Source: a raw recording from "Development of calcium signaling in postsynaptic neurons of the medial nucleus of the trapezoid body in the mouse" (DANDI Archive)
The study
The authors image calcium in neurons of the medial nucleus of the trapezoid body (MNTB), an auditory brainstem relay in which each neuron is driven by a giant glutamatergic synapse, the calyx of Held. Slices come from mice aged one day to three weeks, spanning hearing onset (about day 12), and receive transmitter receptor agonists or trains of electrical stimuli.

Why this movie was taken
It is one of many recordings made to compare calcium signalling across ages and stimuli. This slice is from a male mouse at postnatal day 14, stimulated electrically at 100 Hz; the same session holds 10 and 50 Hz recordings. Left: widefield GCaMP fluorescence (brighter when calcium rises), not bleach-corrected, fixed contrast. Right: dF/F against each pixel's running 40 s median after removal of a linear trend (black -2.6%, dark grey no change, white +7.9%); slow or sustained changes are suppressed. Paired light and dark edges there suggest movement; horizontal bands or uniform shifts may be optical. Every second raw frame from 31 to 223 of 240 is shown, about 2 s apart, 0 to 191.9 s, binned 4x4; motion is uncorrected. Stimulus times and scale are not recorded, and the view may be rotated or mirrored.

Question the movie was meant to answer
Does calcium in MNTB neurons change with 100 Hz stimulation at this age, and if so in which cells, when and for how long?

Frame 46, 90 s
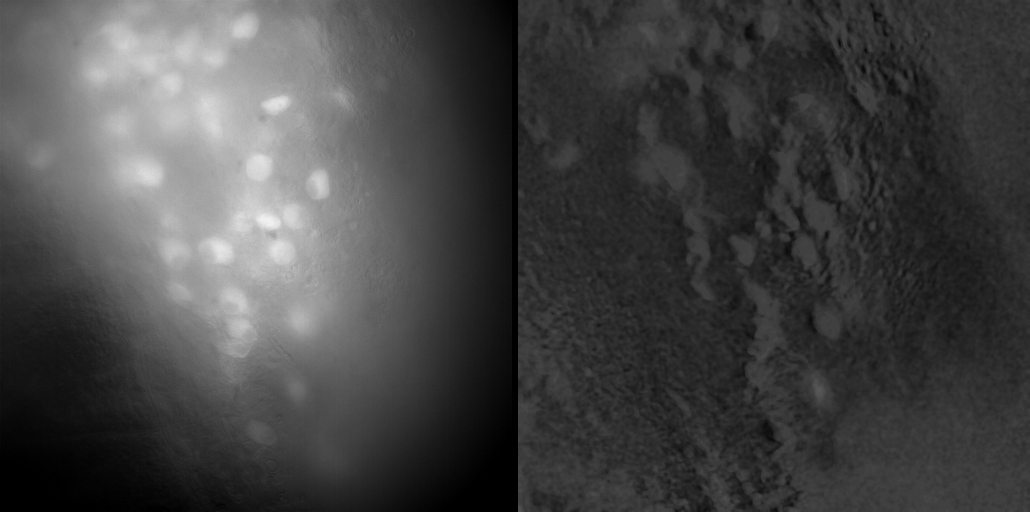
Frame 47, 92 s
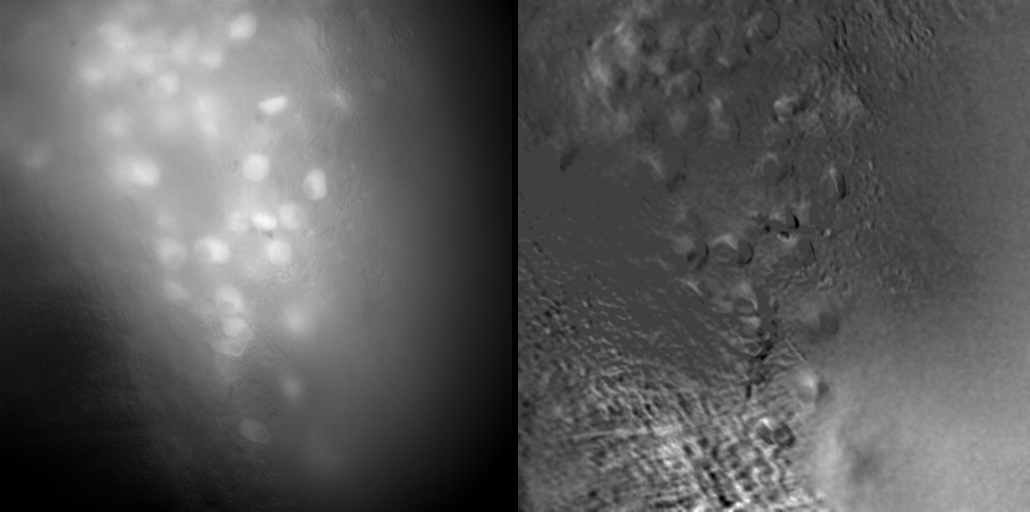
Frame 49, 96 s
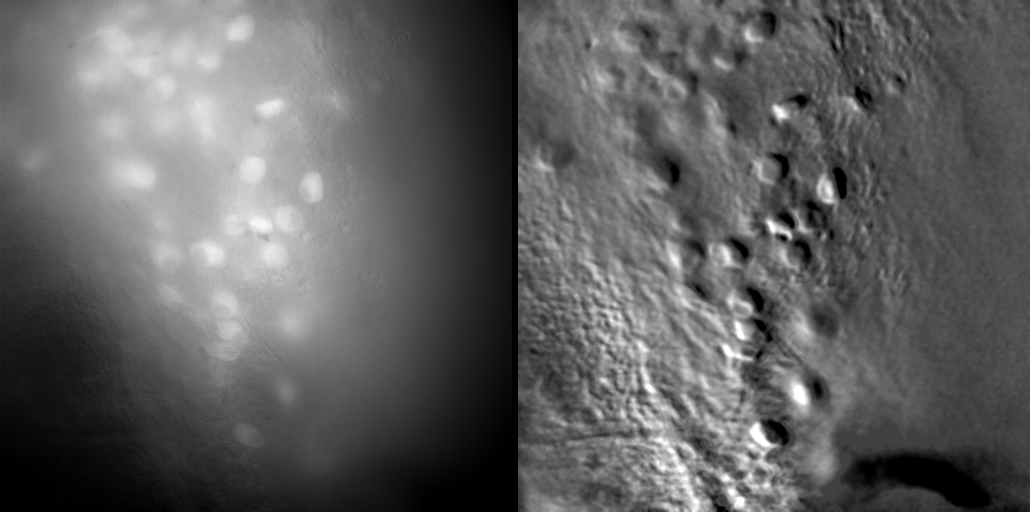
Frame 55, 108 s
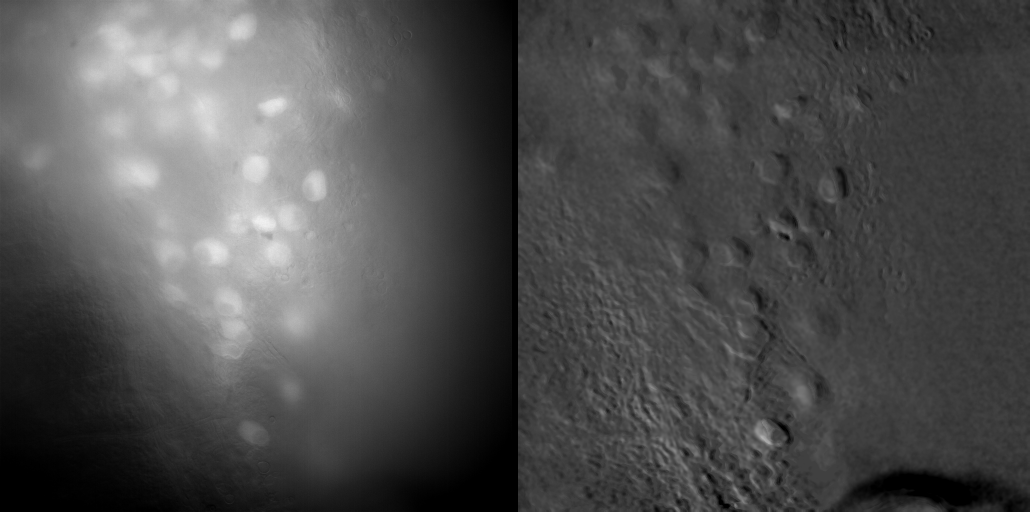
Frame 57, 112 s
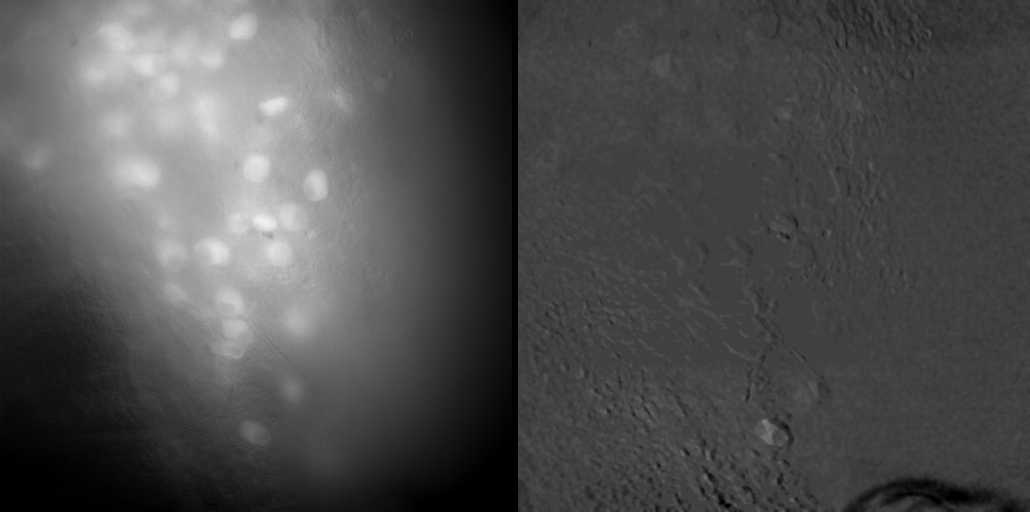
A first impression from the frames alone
One ring-like neuron keeps loading for about 10 s while the tissue that moved with it is already recoiling. Seen: the tip soma brightens abruptly between 90 and 92 s. It then climbs to about 70% above its earlier level over the neuropil by 104 s, although the slice has been moving back since about 96 s. Its cytoplasm brightens more than its nucleus, and at 112-114 s it is still a light body with the tissue back near its 92 s position. Established: a brief calyceal train normally gives a somatic rise that stops growing when the train ends. Inference: a long train, metabotropic receptor-driven store release, failing clearance or injury could stretch the rise. Sharper focus probably adds to its size.

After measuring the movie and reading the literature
One neuron keeps brightening after a slice-wide jolt
In one mouse hearing-relay slice, 2 of 35 measurable neurons, one clearly visible at the edge of the nucleus, kept brightening for about ten seconds after an abrupt jump of the tissue while most others did not, which may be a slow calcium rise but cannot be told apart from a change in focus.

No calcium-insensitive channel or z-stack is available here, so whether this is calcium or focus cannot be decided. What follows is what is seen.

In this P14 slice the tissue is jolted between 90 and 94 s and then creeps back. Another recording from the same animal shows a similar jolt at the same time. I infer that it marks the 5 s train of the paper; stimulus times are not stored.

Median raw fluorescence rises 2.3% at the jolt and is back at baseline within about 16 s. The tip soma differs. Followed with the tissue, its brightness over its surroundings goes from 381 to 485 units during the jolt, then to 641 at 104 s while the tissue recoils, and is still 43% up at the end. Cytoplasm gains more than nucleus, and their difference, which needs no outside background, goes 268 to 411 to 488, never above 316 earlier. The first reader's observation is confirmed, with limits. The cell is one of 2 in 35 whose contrast grew at least 1.2-fold after frame 48. Raw soma light is nearly flat after 94 s; the growth appears as haze fades. And that later growth, 25% in cytoplasm, barely exceeds the 21% that this cell had drifted before the jolt.

For calcium: profile and area stay constant during the growth while integrated light rises 21-35%, brightness does not return with position, and a uniform gain explains 84% of the change. Against: drift before the jolt is also mostly gain-like, 71%; tissue texture shows that the optical section changed and recovered slowly; the nucleus grew more distinct and the outline larger, in many other cells too. I give calcium and focus about 0.4 each for the later growth. The lasting elevation is the least secure part, since only 56% of the change from before to the end is gain.

Repetition is poor: 0 of 13 cells in the same animal's other movie, 0 of 46 at P7, and 3 of 48 at P21 in a movie with different timing and renewed motion.

The source paper averages 8-12 cells per slice and does not describe such a cell. Delayed release onto MNTB lasts only half a second in the closest study opened. Stores, mGluRs, slow clearance and injury are all untested. The mouse line carries tdTomato: an equal red rise would mean focus, a flat red trace calcium.

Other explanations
1. Axial focus change: the jolt overshoots and recoil carries the cell through better focus near frame 53. About 0.4. For: texture decorrelation, shifting cytoplasm/nucleus ratio, late outline growth, 12 of 35 cells drifting by 20% or more before the jump, gain-like drift before the jump. Against: constant profile and area during the growth; no return at matched lateral position; a total change far above this cell's own earlier drift.
2. Haze subtraction: the fading out-of-focus light after frame 48 inflates contrast. About 0.1 as the main cause. For: raw soma nearly flat, haze down about 130 units. Against: cytoplasm minus nucleus, which needs no outside background, also rises 411 to 488; most cells in fading haze show no growth.
3. Injury with calcium loading (a sub-case of calcium). Below 0.1. For: sustained rise, edge position, larger outline late. Against: many other cells also enlarge by up to about 25% by the end, pointing to optics; the nucleus does not fill.
4. Illumination bands, saturation or display gamma: unlikely as the cause. The tip is far from saturation, all sectors agree, the inverse gamma gives the same shape, and the frame 56 flicker is a one-frame dip.

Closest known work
Nearest: PMC13679670 (opened): same data and stimulus, averaged synaptic calcium responses and mGluR-agonist responses that shrink by P14. Left as new: one identified cell's growth after the jolt, unexplained; no per-cell delayed rise is described there.
PMC13197447 (opened, passages): non-calyceal inputs to MNTB give delayed release, but only for up to 500 ms after trains; electrophysiology in gerbil and shrew.
PMC11232372 (opened, passages): injured slice neurons hold high GCaMP with nuclear filling and do not join stimulus-evoked activity; here the nucleus stays dimmer.
PMC7674593 (opened, passages): review placing group I mGluRs on MNTB neurons and mGluR calcium signalling in LSO; a possible mechanism only.
PMC7318612 (abstract only): axial-motion artefacts in two-photon calcium imaging, corrected with a reference channel; the counterpart of the main rival.

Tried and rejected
Simple deblurring as the whole cause: fit still needs gain about 1.5-1.7, no narrowing over 48-54. Lateral position as cause: open loop. One-sided background or dark crescent: all eight sectors agree. Display gamma: inverse gives +62%. Pure-gain test as proof of calcium: rejected, because pre-jump drift is also 71% gain. A fixed >1.2x rise over baseline as a cell detector: rejected, slow drift passes it too. Swelling: outline growth shared by many cells. My first-draft statement that P21 late cells simply followed their field was wrong: at frame 54 the P21 field is back to +0.3% while three cells stay high; corrected. One script stopped on a file name after its main table, one on a plotting error (rerun as 31).
PROCESSING: the clip keeps every second raw frame, 4x4 binned, 8-bit. That blurs the onset to 2 s and could hide a brief peak, but averaging or excerpting would not create a climb over six frames in one cell and a fall in its neighbour. The dF/F panel suppresses slow changes and was not used. Widefield projection through depth is the real weakness: it mixes out-of-focus haze and axial motion into every measurement.

